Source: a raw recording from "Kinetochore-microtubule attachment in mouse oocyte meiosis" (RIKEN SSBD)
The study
The authors ask how the stability of kinetochore-microtubule attachments is regulated in space and time during meiosis I in mouse oocytes, including the roles of Aurora B/C kinases and of kinetochore phosphorylation.

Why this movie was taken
It is one of many raw recordings from live imaging of oocytes in an Aurora B/C inhibitor experiment, not one chosen for what it shows. Left panel: green is mEGFP-CENP-C (kinetochores), magenta is H2B-mCherry (chromosomes), a maximum projection of 17 confocal planes 1.5 µm apart. Right panel: transmitted light, middle plane. The field is 30 µm (0.119 µm per pixel). 43 frames, about 5.07 min apart, 0 to 212.8 min. The archive says AZD1152 was added 3 h after nuclear envelope breakdown, but not at which frame; the set may include untreated controls, so treatment here is unsure. The session has two recordings, probably consecutive parts; "AZD_1" may mean the first. The stage at the first frame is not recorded. Projection removes depth, and microtubules are not labelled. Images are smoothed with fixed contrast; bleaching is uncorrected. Five frames are missing (black). Whole-field jumps are probably microscope re-centring.

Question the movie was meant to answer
How do kinetochores and chromosomes change in position and arrangement over time in an oocyte from an Aurora B/C inhibition experiment?

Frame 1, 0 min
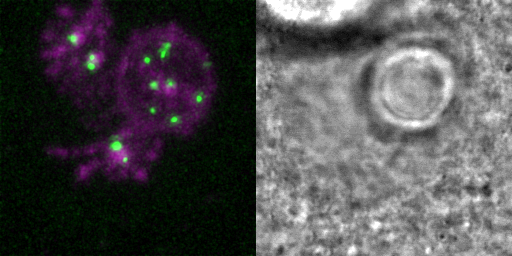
This mouse oocyte is still in prophase I, or at the very start of meiotic resumption, and has built no spindle-scale chromosome arrangement. Its nucleolus is an intact sphere about 9 µm across, lying in smooth nucleoplasm that contrasts with the granular cytoplasm, so the nuclear envelope is probably intact or only just failing. H2B marks loosely condensed chromatin, partly wrapped around the nucleolus and partly in diffuse territories beside it. CENP-C, an inner-kinetochore protein that stays on centromeres, forms only about a dozen foci of unequal size. A mouse oocyte has 20 bivalents, hence 40 sister-kinetochore pairs, so many centromeres must be clustered, some beside denser H2B patches that are probably pericentromeric heterochromatin.

In normal meiosis I, the envelope breaks down, bivalents condense, and microtubules self-organise into a bipolar spindle without centrioles. Each bivalent's two homologous kinetochore pairs are then pulled toward opposite poles. Aurora B/C phosphorylates kinetochores and destabilises their microtubule attachments, allowing errors to be corrected; AZD1152 tests that control by inhibiting it. Because the drug was added 3 h after breakdown, the oocyte is presumably untreated now, and any exposure would fall late in this recording or after it.

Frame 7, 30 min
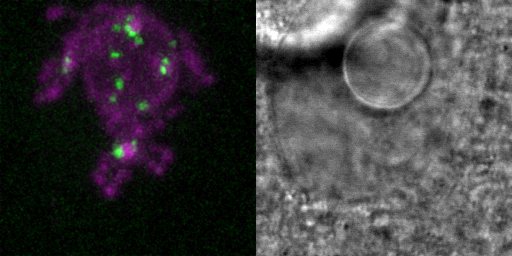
The oocyte is still in prophase I, and its nucleus is probably intact. A smooth, curved boundary, clear by 30 min, now separates the nucleoplasm from the granular cytoplasm, and the nucleolus persists, so the first note's alternative of a failing envelope looks unlikely.

Inside, the chromatin is repositioning. The territory that lay beside the nucleolus with its CENP-C foci has come to overlap it by 20 min, and H2B-marked arms flank the nucleolus by 30 min. Many foci over the nucleolus shift while keeping neighbours, and the cluster below stays together as its arms swing. That favours the nucleus or nucleolus turning or shifting and carrying attached centromeres along, rather than spindle pulling; projection could also make foci seem to converge. In other mouse oocytes, actin-based stirring of the cytoplasm agitates the nucleus and makes the nucleolus more mobile, while microtubules mostly dampen it (PMC9424315), a possible cause here. The lower arms look lumpier, perhaps early condensation.

With breakdown still ahead, drug added 3 h afterwards would fall at or beyond this recording's end.

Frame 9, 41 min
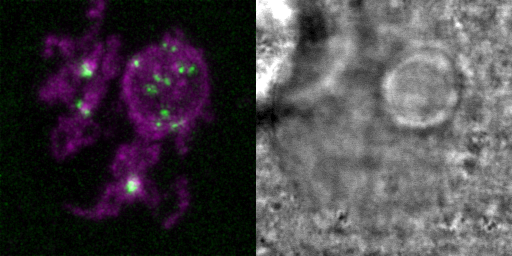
The oocyte remains in prophase I, and its nuclear contents are still shifting. A smooth boundary still separates nucleoplasm from granular cytoplasm. By 41 min H2B forms a nearly complete rim around the nucleolus, with about a dozen CENP-C foci over it. The chromatin that flanked the nucleolus now lies clear of it on one side, across a dark gap, with two bright centromere clusters; the arm on the opposite flank is no longer distinct.

The gap opens mainly between 35 and 41 min, when the nucleolus moves about 3 µm away from the nuclear boundary on that side while the flanking territory stays near it. The nucleolus is therefore being displaced within the nucleus, carrying its centromeres; it may also be turning, but turning alone would not do this. Spindle pulling is unlikely with the envelope intact. The nucleolus probably also moved in depth: its transmitted-light edge blurs and looks smaller, while the H2B rim stays about 10 µm wide, so shrinkage is unlikely.

The lower territory keeps its CENP-C cluster, but its arms have drawn out into thin, curved strands. Flexible chromatin seen from changing angles could explain this, yet H2B also brightens by nearly a fifth between 30 and 41 min, so early condensation remains possible.

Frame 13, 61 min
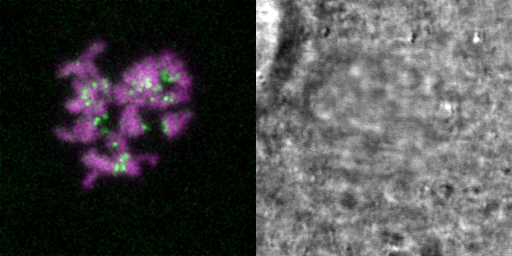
The oocyte has resumed meiosis: its nuclear envelope has broken down between 41 and 61 min. The smooth nucleoplasm and its boundary are gone, mottled cytoplasm fills the area, and the nucleolus is no longer visible as a sphere. In other oocytes, CDK1-cyclin B drives envelope and nucleolar disassembly along with condensation.

The chromatin has condensed into thick, brighter H2B-marked bodies and drawn together from at least 28 to about 19 µm in its longest extent. Compaction probably explains much of this, perhaps with cytoskeletal gathering. One curved mass still resembles a collapsed shell of the chromatin that coated the nucleolus.

The large CENP-C clusters have resolved into more, smaller foci, from about 16 to nearly 30 distinguishable ones, as expected if condensing bivalents pull their centromeres apart. Kinetochores remain scattered, without a ring, plate or evident spindle axis.

Drug addition three hours after this breakdown would fall at about 221–241 min, after this recording ends, so everything here is probably pre-treatment.

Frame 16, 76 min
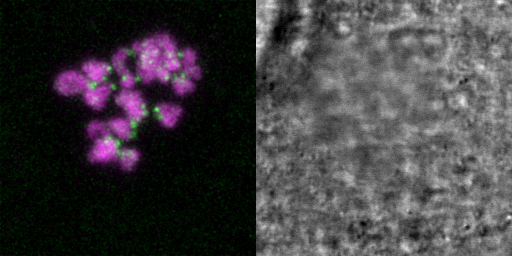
The oocyte is turning its chromatin into compact, separate bivalents, as expected 15-35 min after envelope breakdown. The long arms seen at 61 min have shortened progressively, leaving smooth, rounded, brighter H2B-marked bodies with clearer gaps. The large mass that probably coated the nucleolus is slower to resolve: lobes and a bent body now stand out at its edges, but its core remains crowded. Condensin-driven compaction under CDK1 is the likely cause. The whole group spans about 18 µm, only about 1 µm less than at 61 min, so this is mainly local compaction with little further gathering.

Outside that mass, CENP-C foci increasingly sit at the edges of bodies, often facing neighbours or the central gap, with arms pointing outward. Mouse centromeres lie near chromosome ends, so compaction of arms around formerly clustered centromeres could produce this. Early microtubules drawing kinetochores inward while pushing arms out, as described in other oocytes, could contribute, but no ring, plate or spindle axis is evident yet.

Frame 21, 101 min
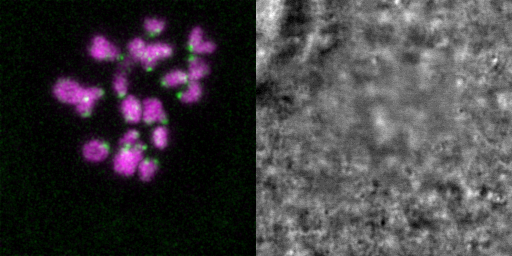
The oocyte is now separating its bivalents, 40-60 min after envelope breakdown. The crowded mass that probably coated the nucleolus holds together until about 86 min, opens by 91 min, and by 96-101 min has resolved largely into discrete H2B-marked bodies with dark gaps. The whole group spreads from about 17 to 20 µm, so outward movement now accompanies compaction. A hollow ring near the lower edge, clear at 81-91 min, nearly fills in; it is probably a ring bivalent tightening or turning.

Many CENP-C foci now cap tapered tips, several facing inward with the bulk of the chromatin outside. That suggests pulling on kinetochores, strengthening the earlier microtubule idea. In other mouse oocytes, a growing microtubule ball individualises bivalents and carries them to its surface, which would also explain the spreading. Bodies still lie centrally and tips point in varied directions, so no belt, plate or bipolar axis is evident, although projection could hide a shell.

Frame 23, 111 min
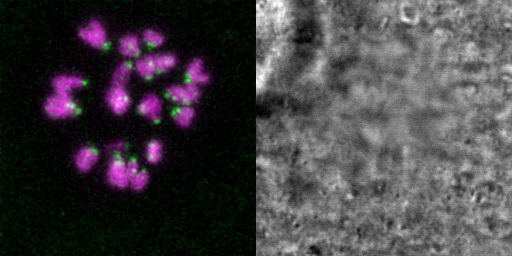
The oocyte is spreading its bivalents outward and turning kinetochores toward the middle, 50-70 min after envelope breakdown. The whole group widens only slightly, to about 20 µm, but by 106 min a chromatin-free gap a few micrometres wide has opened between the central and lower bodies, and it persists. Around the periphery, CENP-C foci now mostly cap the inward ends of H2B-marked bodies. On one flank, two tapered tips have drawn out toward the centre while the bulk stays outside.

Several bodies carry foci on the same inward side, so stretching toward opposite poles is not evident. Radial orientation fits bivalents riding the surface of an unlabelled microtubule ball, with kinetochores inward and arms pushed out, as described in other mouse oocytes.

One central body nearly vanishes at 106 min and returns by 111 min, probably by leaving the imaged depth; this supports a shell seen in projection. No belt or bipolar axis is clear.

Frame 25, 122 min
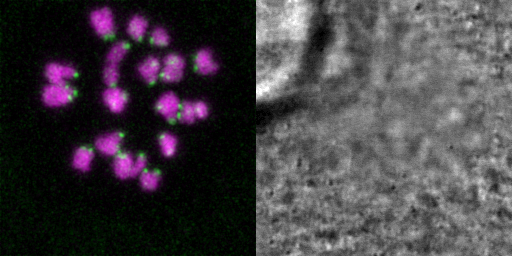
The oocyte is still moving its bivalents outward and apart, 60-80 min after envelope breakdown. The group widens only slightly, to about 21-22 µm, but its interior clears: one central bivalent moves about 2 µm toward its flank in two steady steps, enlarging the chromatin-free space beside it. Most peripheral H2B-marked bodies keep CENP-C foci on their inward side, often in pairs, so kinetochores still face the centre. This fits continued growth of the probable microtubule ball, and a lower body that brightens from near invisibility, probably by moving into the imaged depth, again suggests a shell.

One bivalent stands out as a slender, curved rod about 5 µm long, with a focus at its upper end throughout and another at its lower end by 122 min. Opposing pulls may be holding it extended, the first hint of bipolar tension. It was already this long at 106 min, however, so it is not seen stretching now; it may simply be a long bivalent lying side-on, and the lower focus could belong to the adjoining body. No shared axis or belt has emerged.

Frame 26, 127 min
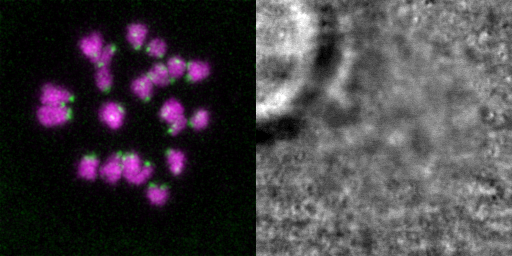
The oocyte is rearranging its bivalents on the probable microtubule ball, 65-85 min after envelope breakdown, rather than expanding the group, which still spans about 21 µm. After allowing for an overall shift, bodies on successive flanks move in the same rotational sense by several degrees, as if the assembly turned together. One bivalent moves about 1.5 µm outward relative to its neighbours and joins the lower row, where CENP-C foci still face inward, widening the chromatin-free interior. On the opposite side, another body approaches the slender rod, so movement is not uniformly outward.

The rod has pulled clear of the body below and keeps its lower focus, so that focus probably belongs to the rod, not the neighbour. This strengthens the case for one bivalent with homologous kinetochores at opposite ends. It remains about 5 µm long, however, so active stretching is unproven. Other bivalents do not share its orientation, and no belt or common spindle axis is evident.

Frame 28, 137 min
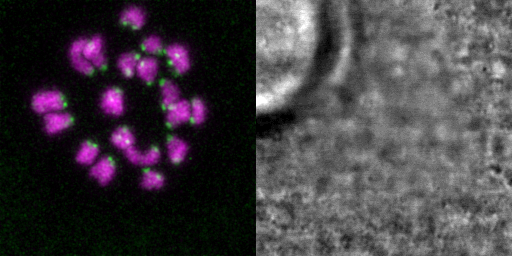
The oocyte is still reshuffling bivalents over the probable microtubule ball, 75-95 min after envelope breakdown. The group spans about 21-22 µm, essentially unchanged, and after allowing for an overall shift, neighbours move in different directions. One lower bivalent moves about 1.5 µm inward while the one beside it moves outward by a similar amount, and the chain on the upper flank breaks up and regroups. Such local sliding differs from the collective turning seen earlier and fits independent, unstable microtubule contacts, though depth changes contribute.

Kinetochores still face inward: CENP-C foci now line one side of the chromatin-free interior. Near the lower edge, a slender body with a focus on its inward-pointing tip bows outward and, with a rounder body that carries its own foci, outlines a U. These are probably two overlapping bivalents, the slender one perhaps held at its kinetochore while its arms are pushed away.

The slender rod is still distinct at 132 min, about 5 µm long, but by 137 min it has probably bent into an arc around the rounder bivalent it was approaching, with a focus still near its lower tip. Losing its straight form weakens the earlier suggestion of sustained bipolar stretching. A ring-like outline is emerging, but it could be a projected shell.

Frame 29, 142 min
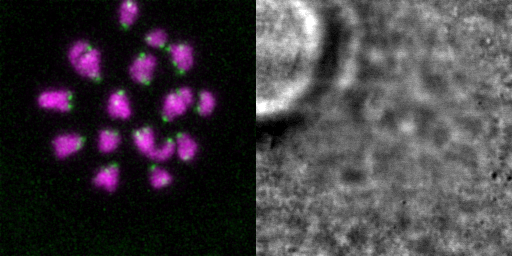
The oocyte is loosening the packing of its bivalents, 80-100 min after envelope breakdown, while the whole group stays about 22 µm across. Bodies that touched along the lower-left flank now stand apart, several having moved about 2-3 µm, and one has probably been drawn into the interior. The ring-like outline suggested at 137 min therefore weakens, and a shell with bivalents sliding over it fits better.

Many kinetochores still face inward: one flank bivalent has two CENP-C foci side by side on its inner edge, probably homologous pairs pointing the same way. The U has shifted as a unit. Its thick body carries two foci at its inward end and its slender arm another at the tip, so it is more likely two overlapping bivalents than a single bent one.

A few bodies show foci near opposite ends, perhaps early opposing pulls. However, two replace adjacent bodies seen earlier, so overlap could explain them, and their axes differ. No common spindle axis is evident.

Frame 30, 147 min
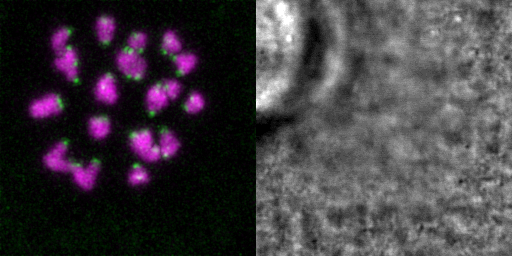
The oocyte is still sliding bivalents over the probable microtubule ball, 85-105 min after envelope breakdown, without building a common axis. After allowing for an overall shift, the outermost bivalent moves about 2-3 µm inward, so the group's longest extent falls by nearly 1 µm to about 22 µm. Two interior bivalents travel about 1.5 µm in parallel, while a nearby flank bivalent moves the opposite way. Neighbours sliding past each other suggests short-lived, local pulling rather than coordinated alignment.

Two lower bivalents now touch. One has become a V, its CENP-C foci on separate inward tips about 2.5 µm apart; its homologous kinetochores may be held inward while the arms are pushed outward. The slender arm of the earlier U shortens to a spur, probably by sliding behind its thicker neighbour or turning in depth. The overlapped mass on the upper-left flank opens into two lobes whose several foci line the inward side, favouring two bivalents there.

One body with foci at opposite ends has resolved into two, so overlap explains that apparent stretching. Another keeps foci at both ends, now paired, leaving bi-orientation or overlap possible.

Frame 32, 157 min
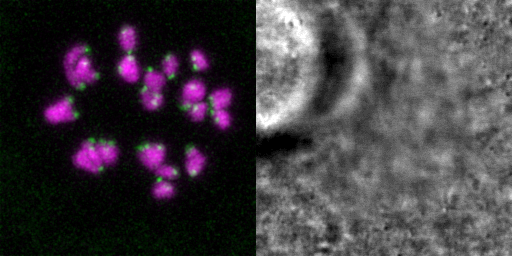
The oocyte is clearing bivalents from the middle of its chromosome group, 95-115 min after envelope breakdown. After allowing for an overall shift, two interior bivalents leave in opposite directions: one moves 3-4 µm to beneath the topmost bivalent, mostly by 152 min, and the other joins the lower-left bodies. The group is still only 21-22 µm across, so this is redistribution rather than much expansion. Sliding over the probable microtubule ball toward its visible rim would explain it. An early belt is possible, but movement in depth could contribute.

Kinetochores beside the cleared space mostly face it: several CENP-C foci line the inner edge of the merged lower-left mass. One right-flank bivalent moves about 3 µm along the edge to meet its neighbour, so lateral sliding continues.

The broad body with paired foci at both ends narrows, then appears as two lobes with another focus near their junction. That favours overlapping bivalents over one bi-oriented bivalent, though stretching remains possible. No common spindle axis is evident.

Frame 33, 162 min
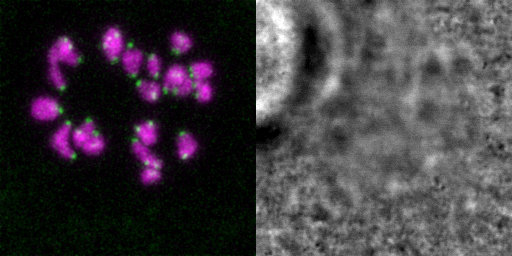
The oocyte is individualising its bivalents further, 100-120 min after envelope breakdown, and more of them now carry kinetochores at opposite ends. The merged lower-left mass has opened: one bivalent separates as a crescent with CENP-C foci at its two tips, about 4 µm apart. That is the form expected if homologous kinetochores are pulled apart while the arms bow outward. The upper-left mass uncurls: the slender arc wrapped around a rounder body at 157 min now extends as a strand about 3 µm down the flank, a focus at its tip. It is probably a separate bivalent unfolding, whether by a kinetochore pull or by turning. In the lower group, another slender rod emerges obliquely from beneath a thick bivalent, with foci near its ends.

Four or so bodies, including the crescent, an upper bivalent whose focus stands clear of the chromatin, and the right-flank bivalent, have their end-to-end foci on roughly similar axes. This is the best hint yet of a shared axis, although overlap explained some earlier cases. Other kinetochores, notably on the left flank, still face inward.

The group stays about 22 µm across and open in the middle, without a plate. Bivalents are probably beginning to bi-orient before they congress.

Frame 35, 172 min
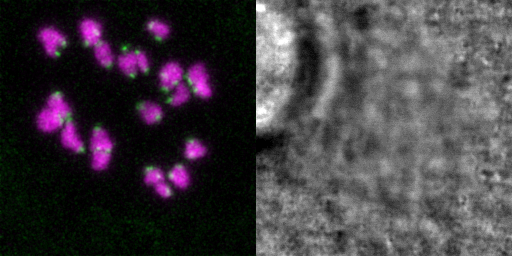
The oocyte is spreading its bivalents again, 110-130 min after envelope breakdown, ending the plateau at about 22 µm. The lower bivalents shift about 3 µm outward, the upper-left ones also move away, and the group's longest extent reaches about 25-26 µm, while its width stays about 20 µm. Because widening is mostly along this oblique direction, the probable microtubule ball may be elongating, though further shell expansion would look similar.

The slender upper-left bivalent parts from its neighbour by 167 min and joins the body below, leaving a compact bivalent with inward-facing CENP-C foci.

The crescent has straightened into a rod about 4 µm long with foci still at its ends. The upper bivalent's stand-off focus also persists, and neighbouring rods lie nearly parallel. Such persistence strengthens the case for opposing pulls in some bivalents. The right-flank bivalent has turned, however, and others still face inward, so bi-orientation remains partial, without a plate.

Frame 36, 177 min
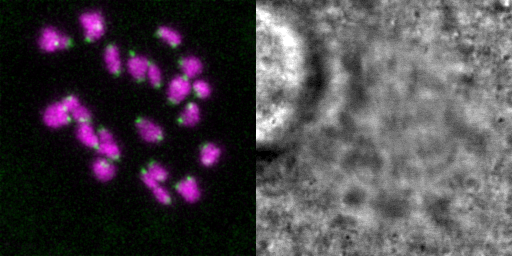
The oocyte is probably turning its microtubule ball into an elongated, bipolar spindle, 115-135 min after envelope breakdown. The chromosome group lengthens from about 25-26 to 27 µm along the oblique direction noted at 172 min but barely changes across it, favouring elongation over even expansion.

More bivalents now carry CENP-C at opposite ends. In roughly six, including the upper row, an interior bivalent and rods on the left flank, the line between foci runs broadly along this axis, strengthening the case for shared bipolar pulling. In other mouse oocytes, spindle elongation stretches bivalents toward opposite poles in this way (PMC12457643). The interior bivalent's foci move from about 2.5 to 3.2 µm apart as its body elongates, suggesting tension, though turning into view could contribute. The upper bivalent's stand-off focus persists without further separation.

Two apparently long bodies, on the right and lower-left flanks, resolve into separate bivalents, so projection still hides overlaps. One right-flank bivalent keeps both foci inward, another lies across the common tilt, and bivalents still surround an open middle: bi-orientation is advancing before congression, without a plate.

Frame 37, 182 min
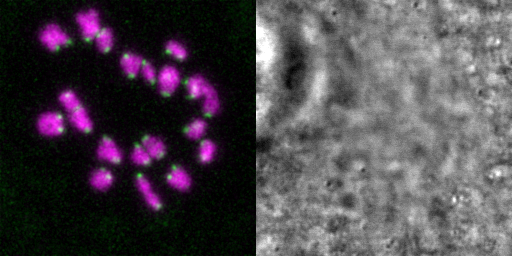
The oocyte is still sliding bivalents over its probable early spindle, 120-140 min after envelope breakdown, mostly out of the middle. One upper bivalent moves about 2.5 µm to the top body, keeping CENP-C at both ends, while the interior bivalent moves about 2 µm to the lower group. This leaves a larger chromatin-free centre.

The group's longest extent falls from about 27 to 26 µm, partly because a lower bivalent moves inward, so the previous note's case for spindle elongation weakens. The shared tilt persists, however. A lower rod, now clear of its neighbour, spans nearly 5 µm with foci at its ends, as it did while overlapped; this favours a genuinely stretched bivalent.

Other kinetochores still face inward, including both foci of a left-flank bivalent. The new right-flank arc, with three visible foci, is probably two overlapping bivalents. Counting it and the left-flank rod as pairs gives about 20 bodies, the expected number. No plate is evident.

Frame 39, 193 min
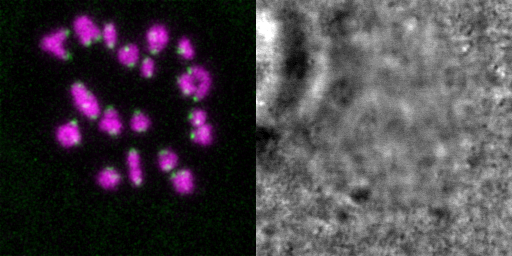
The oocyte is turning more of its bivalents onto a shared axis, 130-150 min after envelope breakdown, but is not yet gathering them into a plate. The lower rod and several upper and interior bivalents keep CENP-C at opposite ends and swing in the same sense, the rod by over 20°. Their positions do not rotate as one group, so kinetochores are probably being realigned by a developing bipolar array. This axis now diverges from the group's longest extent, still about 25 µm, further weakening the elongation argument at 177 min.

Two left-flank bivalents, still facing inward, spread their foci from about 1.5 to 2.4-2.8 µm apart, roughly along the new axis. One opens into a V, suggesting opposing pulls on its kinetochores.

Travel remains mixed: an upper bivalent slides about 4 µm outward past its neighbour, while two touching lower ones part, one moving inward. The left-flank rod's shifting lobes and extra foci support two overlapping bivalents. The right-flank arc becomes a ring with a dark centre. Two foci sit on its inner body and one at each end of its outer arc, which strengthens the reading of two overlapping bivalents, the outer one bowed away from the centre.

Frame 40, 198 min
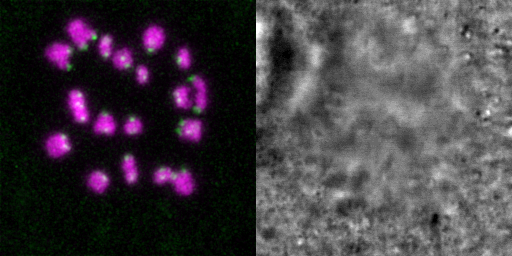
The oocyte's kinetochore pairs draw closer in projection across several bivalents, 135-155 min after envelope breakdown, with no plate forming. CENP-C foci on four interior and upper bivalents go from about 1.6-2.9 to 0.8-1.8 µm apart, and the lower rod shortens from about 4 to 3 µm. Because several change together while the group still spans about 25 µm, their shared axis may be tilting in depth; relaxation of pulling is the alternative.

The two left-flank bivalents also reverse their spread: their foci return to about 1.2 and 2 µm apart and the V narrows, so the pulls suggested at 193 min were not sustained. The nearby left-flank rod swings about 15° toward the upright axis; its row of foci still suggests two bivalents.

On the right flank, the two bivalents that formed a ring at 193 min part: an inner body with inward foci and an outer rod with foci nearly 4 µm apart at its ends. Just below, two bivalents that had been distinct since 182 min merge into one broad body in projection. Bi-orientation thus remains partial.

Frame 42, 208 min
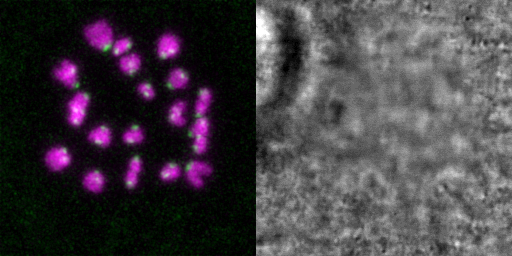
The oocyte is turning several bi-oriented bivalents together onto a newly tilted axis, 145-165 min after envelope breakdown, still without a plate. The left-flank rod swings about 30-35°, passing through upright. The lower rod, the outer right-flank rod and a small upper bivalent turn in the same sense. Their positions follow only partly: upper bivalents shift 1-2 µm sideways, while left-flank ones move against that rotation. Kinetochores are therefore probably being reoriented by a developing bipolar array, rather than the whole group turning rigidly. The group's longest extent also shortens, from about 25 to 23 µm, so it is becoming rounder rather than elongating.

Two bivalents regain separation: CENP-C foci spread from about 1.0 to 1.9 µm in one upper interior body and from 1.3 to 2.0 µm in one on the upper right. The closing at 198 min was thus transient in these, whether from tilt or relaxed pulling.

Others remain inward-facing: the topmost bivalent's foci merge at its inner tip, and the lower-right one splays its arms outward. The right-flank pair that merged in projection at 198 min lines up end to end, about 4-5 µm long with several foci along it, so its length does not show stretching.

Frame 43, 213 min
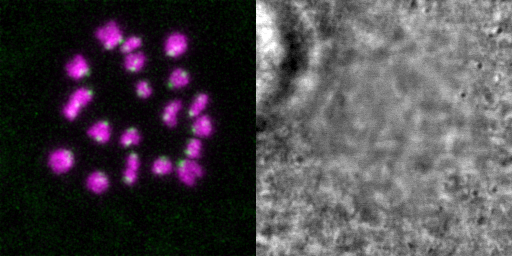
The oocyte ends this recording in prometaphase I, 150-170 min after envelope breakdown, with bi-orientation still partial and no plate. Opposing pulls are becoming more aligned in some bivalents: the left-flank rod tilts about 20-25° further and the outer right-flank rod about 20°, bringing them closer to the shared tilt of the CENP-C pairs in several interior and upper-right bivalents. The lower rod swings slightly back toward upright, however, so a developing spindle axis is likely but not firm. The group keeps shortening, to about 22-23 µm, and is now nearly as wide as it is long.

Other kinetochores still appear unstably held. The topmost bivalent's merged foci separate to about 1.6 µm along its inner edge, while those of the left-flank bivalent below it close from about 1.8 to 0.7 µm; both pairs still face inward.

The two end-to-end bivalents on the right flank move apart. Counting the left-flank rod as two again gives 20. With drug addition calculated for later, this slow, reversible reorientation is probably untreated behaviour.

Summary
A mouse oocyte must attach the two homologous kinetochore pairs of each bivalent to opposite spindle poles. At 0-41 min this oocyte was in prophase I, with clustered centromeres and H2B-marked chromatin that changed position around an intact nucleolus, which itself shifted about 3 µm within the nucleus by 41 min. Between 41 and 61 min the nuclear envelope broke down, the nucleolus disappeared and the chromatin condensed. By 96-101 min most bivalents were discrete. From about 106 to 142 min they spread around an emptier centre, many with CENP-C foci facing inward. Growth of an unlabelled microtubule ball, known from other oocytes, would explain this. Neighbours meanwhile slid past one another. From about 162 min more bivalents carried foci at opposite ends, and several later turned onto roughly similar axes, suggesting a developing bipolar array. The group lengthened to about 27 µm at 177 min but rounded again to 22-23 µm by 213 min. Many changes reversed, and some apparent bending or stretching was overlap. At 213 min the oocyte remained in prometaphase I, with about 20 bodies, partial bi-orientation and no plate.

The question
The movie answers this partly. Kinetochores go from clusters (0 min) to separate foci on condensing bivalents (61-101 min), then mostly face inward around an open centre (111-142 min). Some later lie at opposite ends of bivalents along a loosely shared, shifting axis (162-213 min). Bivalents disperse and slide without congressing.

The movie cannot show what Aurora B/C inhibition does: drug addition, calculated from breakdown, would fall at about 221-241 min, after the last frame, and treatment of this oocyte is unsure. The second recording opens with a closely similar arrangement of 20 bodies, so it probably follows soon after. Within about 15 min there most bivalents lie parallel on a similar tilt, and they gather into a band by about 100 min, which supports the developing axis. Without labelled microtubules or depth, attachment and stretching remain inferred. A matched control and the time of drug addition are needed to judge the inhibitor.

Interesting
1. Chromatin, centromeres and nucleolus change position at 0-41 min. Between 35 and 41 min the nucleolus moves about 3 µm from the nuclear boundary on one side. Displacement is clear; added rotation is possible, and the cause unknown. In other oocytes actin-based stirring mobilises the nucleolus (PMC9424315). Three-dimensional tracking with actin or microtubule inhibitors would test this.

2. The mass that probably coated the nucleolus stays crowded until about 86 min, after other bivalents have separated. Perinucleolar contacts may delay individualisation. I am moderately sure of the delay, but not of the mass's origin. Photoactivating perinucleolar chromatin before breakdown would trace it; removing the nucleolus would test its role.

3. CENP-C foci on several bivalents close together at 198 min, and some spread again by 208 min. Pulling may relax and resume across the array, or its axis may tilt in depth. The reversal is clear in projection; its cause is not. Three-dimensional inter-kinetochore distances with labelled microtubules would separate these, and brief nocodazole treatment would test whether spreading needs microtubules.

